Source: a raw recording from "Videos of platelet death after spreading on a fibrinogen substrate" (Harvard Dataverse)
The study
Blood platelets were allowed to spread on a 100 µg/ml fibrinogen substrate and filmed by epifluorescence. The deposit holds three distinct videos, made to document what becomes of platelets after spreading. There is no designated control, and species, fluorescent label and any agonist are not recorded.

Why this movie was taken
It is one of these recordings. Its source video moves between fields and was split at the stage jumps; this is the third of three fields, a brief later view whose earlier history is not shown. The fields are not independent experiments. Flow is inferred only from the file name; its rate, direction and timing are unknown. Grey is the single fluorescence channel, perhaps a membrane or surface label (inferred); brightness is not a known readout of calcium or viability. There are 42 frames (source frames 190-231 of 238); frame interval and time since adhesion are unknown. Field 46 x 34 µm, about 0.096 µm per pixel. Focus and stage position are not constant, so whole-field blur, shifts or brightness changes are likely instrumental. The brightest areas can be saturated. Frames come from a lossy AVI with 4x4 pixel averaging, one fixed contrast, no registration or bleach correction.

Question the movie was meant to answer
What, if anything, changes in the shape, outline and fluorescence of platelets that have already spread on fibrinogen?

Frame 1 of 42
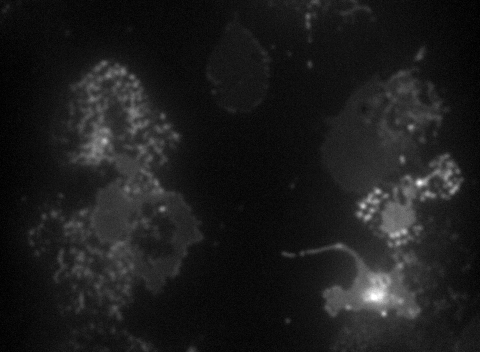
Platelets are anucleate cell fragments that grip fibrinogen through the integrin αIIbβ3. In other work, this binding drives actin assembly that flattens the disc into a thin lamella, fed by membrane from the open canalicular system, while granules gather centrally and myosin tension pulls against the adhesions. This movie asks what happens to shape, outline and membrane continuity once spreading is over, possibly under flow.

Neighbouring platelets here are already in very different states. One teardrop-shaped platelet, roughly 6 by 9 µm, is still a continuous thin sheet with a slightly brighter rim, as expected if the label marks membrane. The lowest bright platelet keeps a thick, intense centre, probably stacked membrane or granules, with blunt lobes and a tether about 10 µm long, suggesting that its body retracted, or was pulled, from an adhesion. Others have lost continuity: smooth remnants lie among patches of submicron beads and short tubules, most strikingly around the small rounded body above the tethered platelet. These patches probably are lamella that broke into vesicles or tubules still stuck to fibrinogen, although clustered adhesion sites or ventral membrane folds could look similar. Because the earlier history is missing, one frame cannot show whether fragmentation is continuing or finished.

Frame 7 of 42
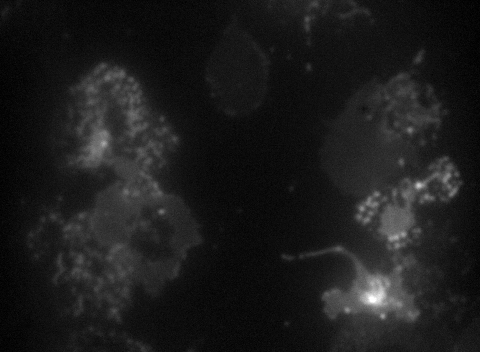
The platelets and their fragments hold their arrangement through this interval, with no resolvable retraction, new breakage or vesicle release. Beads around the small rounded body keep the same neighbours, and the larger beaded patches keep their outlines. Free submicron vesicles would normally wander by diffusion or wash away in any flow, so this persistence suggests that the beads are anchored to fibrinogen, probably through retained αIIbβ3, or still joined by membrane too thin to resolve. It does not separate broken lamella from clustered adhesion sites or ventral folds.

The tethered platelet also keeps its lobes and its bent process. A free strand under tension would straighten, so the lasting bend is probably pinned to the substrate, or the strand carries little tension. The softer beads and dimmer sheet edges accompany a field-wide focus change, so they are not evidence of membrane fusion or label loss. Any fragmentation is either finished or too slow to register here.

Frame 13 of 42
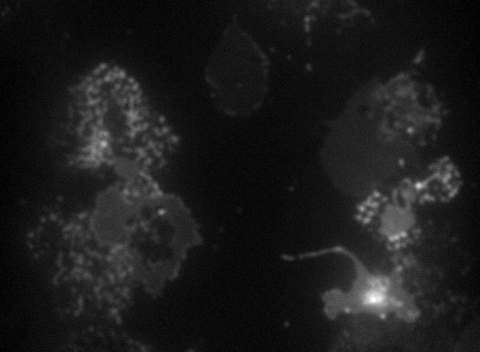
The platelets again hold their shapes, with no resolvable retraction, breakage or bead loss. The focal plane shifted gradually over this interval: beads and thin sheet edges sharpen together while the looped texture in the core of the tethered platelet softens, though its loops can still be traced. At frame 1 the beads and the loops were both sharp, so any height difference between the flattened lobes and the core must be small or is not measurable here. A thick, folded body of membrane or granules remains the likely reason for the bright core. Its softer look is not evidence of fusion or secretion.

In the left lower platelet, a smooth sheet now shows a notched, spiky margin and irregular gaps inside it. Such an edge could form where membrane pulled back between αIIbβ3 adhesions, leaving the attached points behind, and the gaps could be places where the sheet tore or thinned. Neither the margin nor the gaps visibly advance, so this platelet probably records earlier damage, though slow change remains possible.

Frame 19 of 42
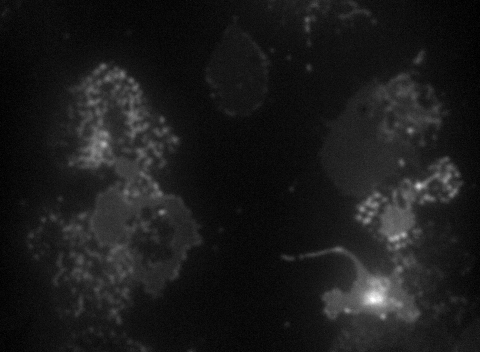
The platelets and their remnants stay mechanically stable, with no resolvable retraction, tearing or bead loss. The gaps inside the lower left platelet neither widen nor close. A bare hole in a fluid bilayer normally reseals quickly, so these gaps are probably not open membrane edges. More likely, the upper and lower membranes of the flattened lamella have joined around each gap, with adhesions or residual cortex holding the rim in place. Local thinning of the sheet is still possible.

The small rounded body likewise keeps the short looped strands leading toward its beaded patch, along with the bright knot between them. Unsupported membrane tubules tend to shorten or pearl into beads, so attachment to fibrinogen or some remaining cytoskeleton probably stabilises these strands. Their coexistence with beads fits incomplete breakup of a tubular network, but no strand is seen becoming beads here. The slight sharpening of thin sheet edges follows focus, not renewed spreading.

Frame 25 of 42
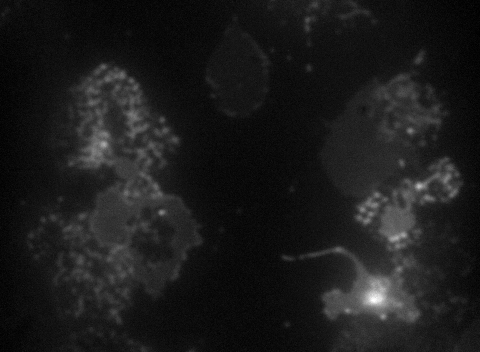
The platelets remain stable, with no resolvable retraction, tearing or bead loss. In the large upper right platelet, a dim, smooth sheet still meets a reticulated, beaded region along an unchanged boundary. If lamella were being converted into tubules and vesicles by an advancing front, the textured region should invade the sheet. It does not, so any such conversion has stopped or is too slow to see here. The two textures may instead belong to overlapping platelets.

The tethered platelet's process also keeps a faint interruption near its far end, with a short terminal piece beyond it. This could be a membrane neck too thin to resolve, or a severed tip still held to fibrinogen by αIIbβ3. Neither side recoils, so the strand probably carries little tension or is anchored along its length. A brief field-wide smear resolves into the same bead arrangement, so it was not bead fusion.

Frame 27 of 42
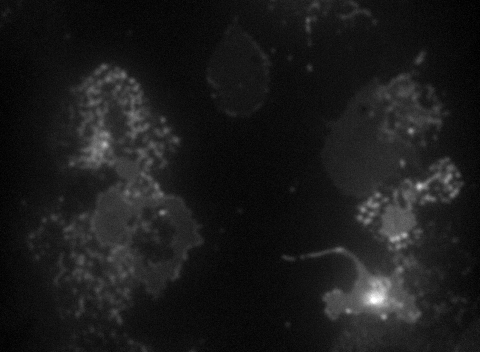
The platelets and their remnants remain stable, with no resolvable retraction, tearing or bead loss over this short interval. Slightly better focus now resolves the bright band along the lower edge of the small rounded body into a short row of beads, and separates the beads in its side patch, spaced somewhat under a micron apart. Such fairly even spacing would fit pearling, in which membrane tension divides a tubule into regular swellings, but repeated adhesion sites under intact membrane could produce it too. The beads keep their positions, so the row was resolved rather than newly formed.

The core of the tethered platelet regains a small loop beside its brightest spot while the beads also sharpen. A thick, folded core remains likely, but its height above the beads is uncertain. The loop's return also supports the view that its earlier softening was not membrane fusion or secretion.

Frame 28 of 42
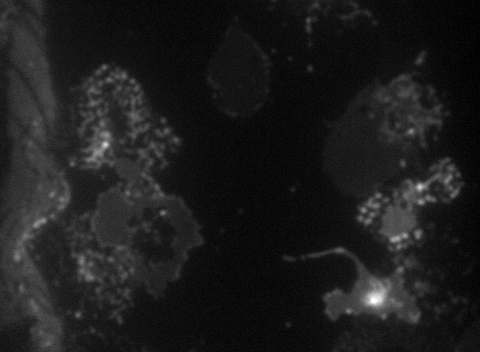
The quiet period ends abruptly, and the change reaches well beyond one platelet. A long, folded, fluorescent sheet has arrived beside the left platelets between two frames, crossing the whole 34 µm field height, too large and too sudden to be one platelet spreading. It is probably a detached film, perhaps platelet membrane or adsorbed protein carrying it, moved in by flow or peeled off and folded nearby. Its entry is not captured, and a pause in recording could hide slower steps.

The lower left platelet has lost its outermost beads from ground the sheet leaves uncovered, while beads nearer its smooth sheet now form a clump about one and a half times as bright. The upper left platelet keeps most of its beads, but its left fringe is altered and a bright oblique streak stands out in its centre. Some 30 µm from the film, a new bright bead stands beside the small rounded body, another faint one appears beside the tethered platelet, and that platelet's core and surrounding haze dim by about a quarter. A force acting across the field, such as flow, would explain scattered rearrangement better than contact with the film alone, although reduced haze and slightly better focus contribute. Weak αIIbβ3 attachments probably gave way, which narrows my frame 7 view of anchorage, while the notched margin and bent process hold.

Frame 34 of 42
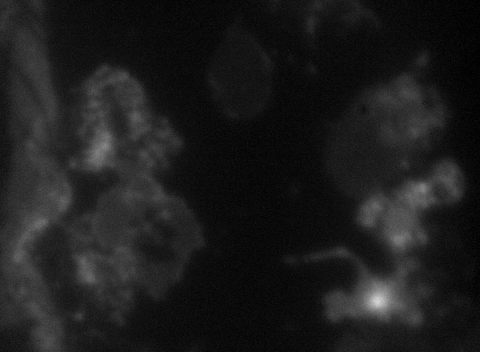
The displacement did not continue: the folded sheet keeps its course and folds, and the platelets beside it show no further resolvable tearing or retraction. A loose film in sustained flow would be expected to keep sliding or flapping, so this one has probably snagged on fibrinogen or platelet remnants, or the force that brought it has eased. The bright seam of beads along its edge stays in place, and the lower left platelet's brighter clump neither spreads back over the cleared ground nor visibly loses more material. Its damage therefore looks like one abrupt detachment, not progressive peeling.

The bead patches around the small rounded body seem to merge into smooth lobes, but defocus explains this: individual beads partly return at frame 33 before blurring again. They did not fuse, and the tethered platelet's broader core glow is not evidence of swelling or secretion. Smaller losses of beads could now go undetected.

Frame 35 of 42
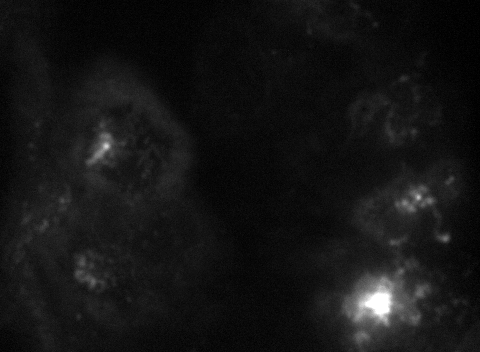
The platelets' thin parts change abruptly, and focus alone does not account for it. The teardrop platelet, the notched sheet and the bent process fade or vanish, the folded film dims, and a broad halo with a dark, finely beaded interior replaces the beaded rim of the upper left platelet. Yet the right lobe of the tethered platelet, the small beaded patch above it and the fine debris beside it keep the same sharp pattern, with debris contrast unchanged, so the substrate there stayed in focus under similar light. The sheets may have lifted off or been lost, the plane may have tilted, or uneven illumination or a gap in recording may intervene. The movie does not say which, and the halo could be defocused rim or raised membrane.

The tethered platelet's core saturates with short projections, and compact structures persist over other remnants. The bead cluster in the lower left platelet occupies the site of the clump that formed at frame 28, so it is probably material gathered then, not a central mound kept since spreading. The rod in the upper left platelet likewise matches the streak first distinct at frame 28. Near the small rounded body, a curved strand reaching a bright knob becomes resolvable, perhaps a membrane tubule extending into the medium; it need not have just formed. Core brightening is not evidence of activation or secretion.

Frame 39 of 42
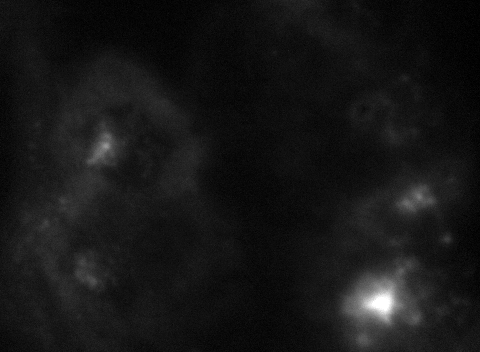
The platelets show no resolvable retraction, detachment or release of material. Their rod-like centres, compact bead clusters and the tethered platelet's core return to the same places after a severe focus loss at frame 38. The upper left platelet's halo widens with that blur, so the widening is not evidence of renewed lamellar spreading, though what the halo consists of stays unresolved. Likewise, the core's smaller saturated area reflects light spreading out, not membrane or granule loss.

Near the small rounded body, the knob stays within about 0.2 µm of its place relative to the bead cluster, even as the strand between them fades. A flexible tubule free in the medium would be expected to swing by thermal motion or trail in flow, so my frame 35 idea that it reaches freely outward is now weaker: the knob is probably anchored, or its strand is stiff. A lobe beside the tethered platelet's core dims earlier than the bead cluster, probably because it sits at another height, although slight movement cannot be excluded.

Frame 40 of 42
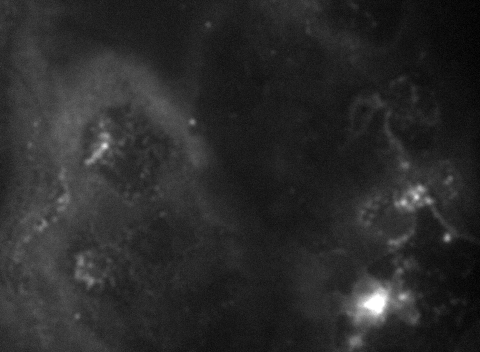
The platelets' raised structures have been abruptly rearranged, the second sudden change after the film's arrival. The strand from the bead cluster, curved onto the knob until now, runs straight, passes just beside the knob and continues beyond it. A hooked strand in the looped upper right remnant, which ended at a bright bead, is replaced by one extending about 6 µm to a bead near this cluster, and the earlier bead has gone from its place. The knob has shifted by up to half a micron relative to the cluster. Because both strands are drawn out in roughly the same direction, flow or a pull on the membrane probably straightened them, and the first is a flexible tether, not a stiff rod. Continuity between the two platelets is unproven.

The tethered platelet's lower lobe is displaced about 0.5 µm relative to the cluster, and its core by about 0.2 µm. The lobe that lay to one side of the core has gone from its site, while a bright spot stands about 1.5 µm nearer the core, perhaps the same material moved. These shifts suggest mechanical displacement, but not active retraction.

Diffuse light more than doubles over the left and centre while the lower right dims slightly. Debris there keeps its contrast, so uniformly stronger exposure does not explain it; fluorescent material overhead or uneven illumination could. The bead cluster, rod and clump keep their arrangements, so the frame 39 fading was not breakup.

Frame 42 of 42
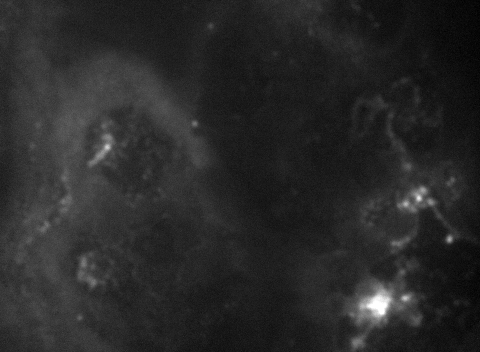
The platelets end the recording without further resolvable retraction, breakage or release. The tethered platelet's core, the knob, the bead cluster and the rod-like centre of the upper left platelet all shift together by about 0.3 µm, as stage drift would produce. Both straightened strands keep their courses and the haze stays high, so the rearrangement at frame 40 was a step that neither continued nor reversed.

The tethered platelet's core now resolves into irregular lobes, and a thin stalk about 2 µm long becomes clear between it and the lower lobe. The side patch by the small rounded body fades at the same time, so a small focus change probably exposed the stalk; it need not have formed now. Such a stalk fits membrane left behind as the body rounded up or drawn out when the lobe shifted, and neither was followed directly.

Across this field, beaded remnants mostly persist through long quiet intervals broken by three abrupt changes: the film's arrival with bead loss, the disappearance of thin sheets at frame 35, and the straightening of strands at frame 40. No gradual, spontaneous fragmentation was seen, and whether the sheets detached remains open.

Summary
Platelets grip fibrinogen through αIIbβ3. In other work, actin assembly spreads them and myosin pulls against the adhesions. Spreading was already over here. At frame 1, one teardrop-shaped platelet is an intact sheet, another has a thick core with a bent tether, and several are smooth remnants among submicron beads and short tubules, probably fragmented lamella. From frames 1 to 27, these structures keep their arrangement, so the beads are probably anchored and any breakup has finished or is too slow to register. Three abrupt changes follow. At frame 28, a folded fluorescent film appears beside the left platelets; the lower left platelet loses its outermost beads and others form a brighter clump, the upper left platelet and remnants some 30 µm away also change, and the tethered core dims. At frame 35, thin sheets and the bent process fade while nearby debris stays sharp, leaving compact clusters, a rod and a halo. At frame 40, two strands straighten, parts of the tethered platelet shift by up to about half a micron, and diffuse light more than doubles over much of the field. Between these steps little moves. The frame interval is unknown, so no event can be timed, and gaps in recording cannot be excluded.

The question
This movie answers the question partly. Over frames 1–27, spread platelets do not resolvably change shape or outline; comparing frames 1 and 19 shows this best. The changes come as sudden steps at frames 28, 35 and 40. Bead loss at frame 28 and strand straightening at frame 40 look mechanical, fitting flow, although flow cannot be confirmed. The loss of thin sheets at frame 35 is not explained by one focus shift, because substrate debris beside the tethered platelet keeps its sharpness and contrast, but lift-off, a tilted plane and uneven illumination remain possible. No fluorescence change can be assigned to platelet activation or secretion. How these platelets fragmented is not shown, because that happened earlier. In the first field of the same recording, however, one smooth spread platelet becomes a perforated network with a brighter centre between two consecutive frames while its neighbours hold, so fragmentation can be abrupt and limited to one platelet.

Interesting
First, smooth sheet and beaded membrane sit side by side with fixed boundaries, and gaps in the lower left sheet neither heal nor widen (frames 1–27). Residual cortex or adhesions may stabilise some regions while others pearl. The stability is clear; the cause is a guess. In dying platelets elsewhere, fragmentation accompanies calpain activation (PMC6591288); whether that applies here is unknown. Imaging from the onset of spreading with membrane, actin and αIIbβ3 labels, with and without calpain or myosin inhibition, would test it.

Second, the lower left platelet's outer beads are lost at frame 28 while its notched sheet holds, and a clump formed then persists as a compact cluster to frame 42. Fragments may adhere more weakly than sheet. I am confident of the loss and the clump, not the reason. Calibrated shear ramps with integrin labelling would test adhesion strength.

Third, curved strands seen at frames 35–37 are straight at frames 40–42, one passing beside the knob it had curved onto. They may be flexible membrane tethers drawn out by flow; continuity and height are uncertain. Fast confocal stacks during switched flow, followed by electron microscopy, would test this.

